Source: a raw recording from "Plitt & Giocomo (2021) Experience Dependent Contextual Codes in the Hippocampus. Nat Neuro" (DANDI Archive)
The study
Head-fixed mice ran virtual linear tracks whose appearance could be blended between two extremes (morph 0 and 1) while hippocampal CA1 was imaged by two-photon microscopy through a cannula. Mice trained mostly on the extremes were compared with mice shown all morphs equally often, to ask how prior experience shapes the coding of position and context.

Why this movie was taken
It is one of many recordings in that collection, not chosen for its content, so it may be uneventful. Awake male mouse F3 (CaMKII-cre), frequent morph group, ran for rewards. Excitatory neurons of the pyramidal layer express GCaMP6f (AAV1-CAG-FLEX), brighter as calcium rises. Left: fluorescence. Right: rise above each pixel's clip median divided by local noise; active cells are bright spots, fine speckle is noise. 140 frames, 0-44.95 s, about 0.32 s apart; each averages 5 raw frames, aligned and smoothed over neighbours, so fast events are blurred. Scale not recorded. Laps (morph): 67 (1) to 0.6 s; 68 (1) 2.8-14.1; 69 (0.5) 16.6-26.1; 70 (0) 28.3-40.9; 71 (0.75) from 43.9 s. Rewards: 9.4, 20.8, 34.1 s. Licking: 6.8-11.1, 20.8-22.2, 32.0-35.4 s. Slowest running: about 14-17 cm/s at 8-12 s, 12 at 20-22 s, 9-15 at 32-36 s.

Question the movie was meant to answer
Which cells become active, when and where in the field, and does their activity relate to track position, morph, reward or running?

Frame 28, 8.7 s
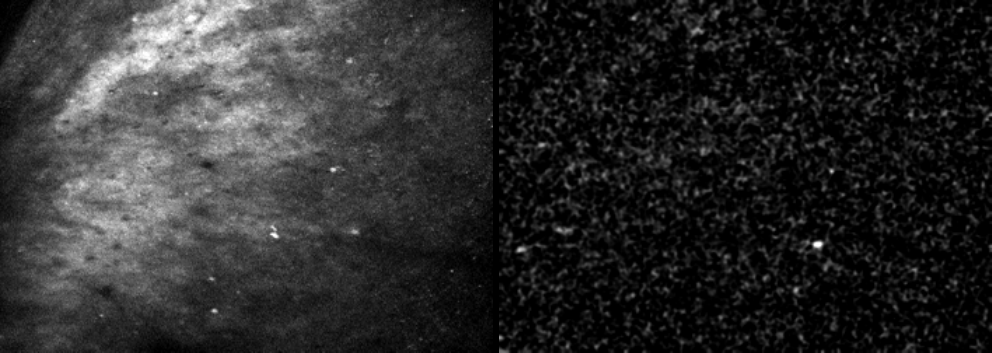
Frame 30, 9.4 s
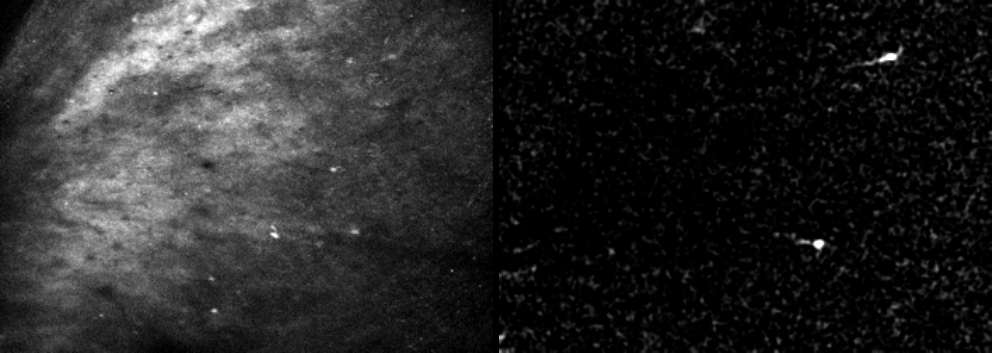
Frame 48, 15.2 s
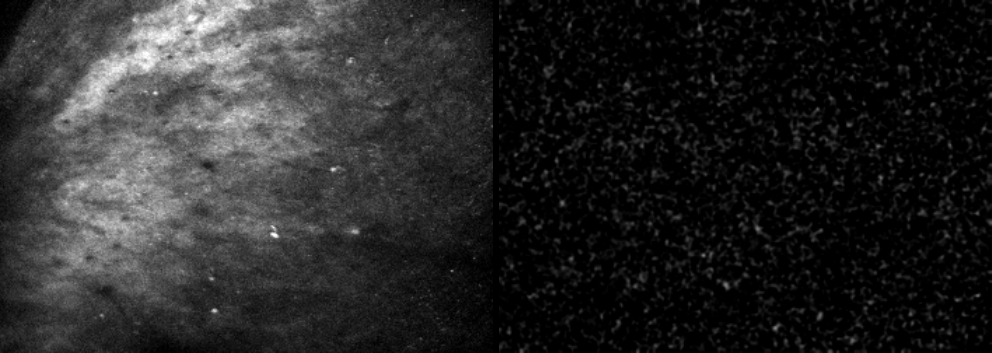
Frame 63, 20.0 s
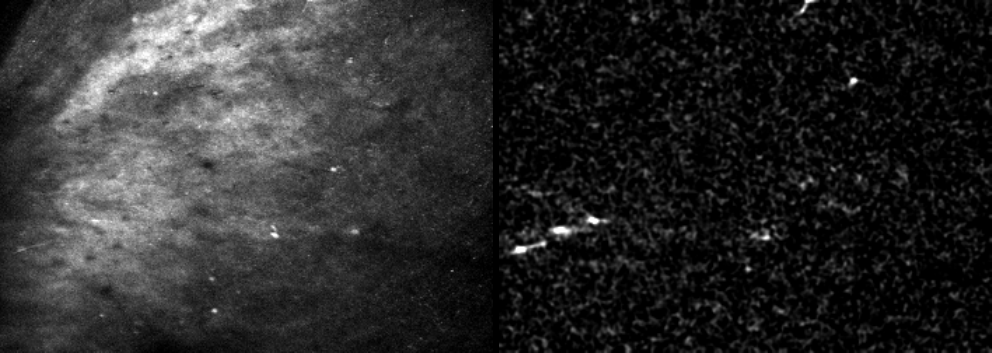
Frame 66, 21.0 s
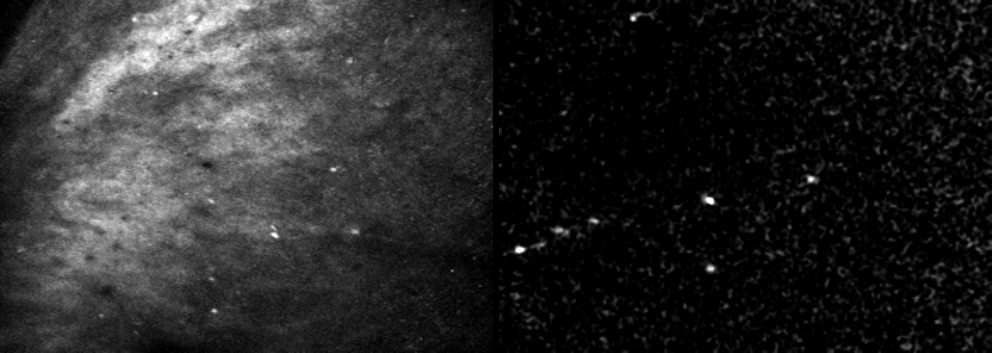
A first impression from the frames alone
At every reward at least one neuron fires twice, once around delivery and again about 2 s later. Seen: both lap 68 cells are up at 9.1-9.4 s, nearly lost at 10.3 s and back at 11.3 s. The lap 69 central cell is up at 20.4-21.0 s, faint at 22.0 s and bright at 22.3 s. The lap 70 edge process is up at 34.0-34.6 s, nearly gone at 35.2 s and back by 36.5 s. Known: a decaying GCaMP6f signal cannot rise again without new calcium. Inference: the earlier notes stressed that different cells resume after each reward, but a two-phase response within the same cell is shared by all three. It could bracket consumption, with one phase at arrival or reward and one at its end, while inhibition or a network pause separates them. Caution: the steady spots dim slightly at 10.3 s, so tissue motion may deepen that gap.

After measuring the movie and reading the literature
Two hippocampal cells flare twice near one reward
At one of three rewards, two hippocampal neurons clearly brightened, faded and brightened again about two seconds later; the flashes are real, but whether they reflect reward, place or a change in the mouse's state could not be tested in this short clip.

The test that would settle this, the same cells over many rewards with last lick and run onset separated, cannot be run in a 45 s clip with three rewards on three different track morphs. What follows is therefore mostly about what was seen.

At one of three rewards, two neurons clearly flare twice. Both peak at 9.4 s, fall by 84% and 91% by 10.3-10.7 s, and peak again together at 11.6 s, 10 and 13 sd above baseline. Their shapes match between phases (0.86 and 0.87), the image moves at most 0.05 px, and static texture changes by under 5%. Averaging cannot make such a pair: a simulated single burst stays single, and close pairs merge. A decaying GCaMP6f signal does not rise again without new calcium, so these two cells very probably fired again.

The other two examples are weaker. The lap 69 re-rise is about two whole-trace sd. The lap 70 process repeats at half height (5 sd), beside another process that joins only then. By a uniform detector the three rewards give 2, 0, 0 doubles (strict) or 2, 1, 0 (relaxed). Of ten reward-time peaks in the clip, two are strict doubles. "At every reward" is too strong.

The cause is untested. I favour, at about 50%, bursts separated by a slow passage through a short stretch of track: the mouse advances only 18 to 42 cm between flares. Across six movies doubles follow 11 of 113 reward-time peaks and 10 of 160 at other slow moments (p=0.36), against 43 of 1410 while fast.

Several results go against that reading. Both lap 68 cells are silent at the same positions on the next two laps, though those had other morphs. The lap 69 cell is also active near 413 cm on lap 70. The lap 70 process is active at two different positions, both within 3 s after a reward. Slow moments away from reward hold no doubles in three movies, the main clip included. A shared state change remains open, since two distant cells paused together, but that is one pair at one event.

Nor do other movies support a reward code. In the same mouse, doubles occur at both rewards but also in 39% of non-reward windows. In F2, focus shifts in step. In the three others, none is strict and cells active at reward did not fire again at lick end.

The nearest paper I opened, PMC12229899, reports CA1 cells tied to reward-relative position or to the speed profile. Paired bursts in two cells at one reward are all that is left beyond it. The source paper could not be read.

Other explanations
1. Shared change of state (arousal, theta, speed) pausing active cells during drinking, about 20%. For: the two distant lap 68 cells pause together and re-peak in the same frame (n=1 pair); 1-2% global dips at 10.0, 21.3, 35.2-35.6 s. Against: similar dips occur all through the clip, with no clear period (autocorrelation at most 0.22 beyond 0.7 s); no LFP, pupil or face data.
2. Chance and choice of cells, about 20%. For: four sites hand-picked; 2 of 3 rewards at best by detector. Against: 7% of non-reward windows in the main clip hold a double and lap 68 has two.
3. Reward-bracketing code in one neuron (arrival or reward, then end of consumption), about 7%. For: second rises start near last lick (11.1, 22.2, 35.4 s); the lap 70 process is active after two rewards at different positions. Against: last lick coincides with resumed running; in three movies with longer licking no reward-time cell re-peaked at lick end (0/3, 0/6, and 0/13 apart from one 2 s after lick end); 8 of 10 reward-time peaks in the main clip have no strict second peak.
4. Motion or focus, about 3% for the main clip: structure changes under 5% while lap 68 signals fall 84-91%. Serious in F2, where the focus measure runs 0.983, 1.033, 0.957 at 31.0, 32.7, 33.3 s.
5. Processing: see the tests in tried_and_rejected; not a cause of the lap 68 pair, but able to exaggerate the weak lap 69 rise on the right panel.

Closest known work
Nearest, PMC12229899 (Sosa et al. 2025; opened, passages): two-photon CA1 in mice on a 450 cm virtual track with hidden reward. Same: many cells active around and after reward, some locked to a phase of the speed profile. Differs: the passages read do not describe one cell firing twice about 2 s apart. Left as new: only the paired bursts of two cells at one reward, untested as to cause.
PMC13400744 (opened, passages): CA1 place cells keep firing in-field during immobility and a subset increases with behavioural-state changes. Differs: silicon probes, imposed stops, not reward drinking.
PMC9636178 (opened, passages): reward cells fire near and within 2 s of reward (0.9% of active cells). Two-phase response not described in the passages read.
PMC6435828 (not opened; abstract only): separates goal wait from consumption.

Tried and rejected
- Could projection, averaging or excerpting make it? A simulated single burst passed through 5-frame averaging and 1-2-1 smoothing gives one peak; pairs 1.0 s apart or less merge. Averaging therefore hides pairs and does not create them. It was measured on the left panel, so right-panel scaling is not the cause. Single-plane imaging means out-of-plane shift is judged only by static structure. The 45 s excerpt allows selection of cells and laps, and could create the 'every reward' pattern.
- Motion in the main clip: rejected.
- Slow global rhythm: no clear period.
- Special 2 s gap: near reward 1.3-3.2 s, elsewhere 1.3-3.9 s in a 1-4 s search.
- Lock to lick end: not found in three long-lick movies.
- Same place on other laps: tested, did not support a stable place field.
- Slowness as sufficient cause: tested, not supported in three movies including the main one.
- F2 as replication: rejected, focus.
- Earlier version of this report: probability of the slow place-field reading lowered from 70% to 50% after a check.
- p values pool sites and mice and are rough.

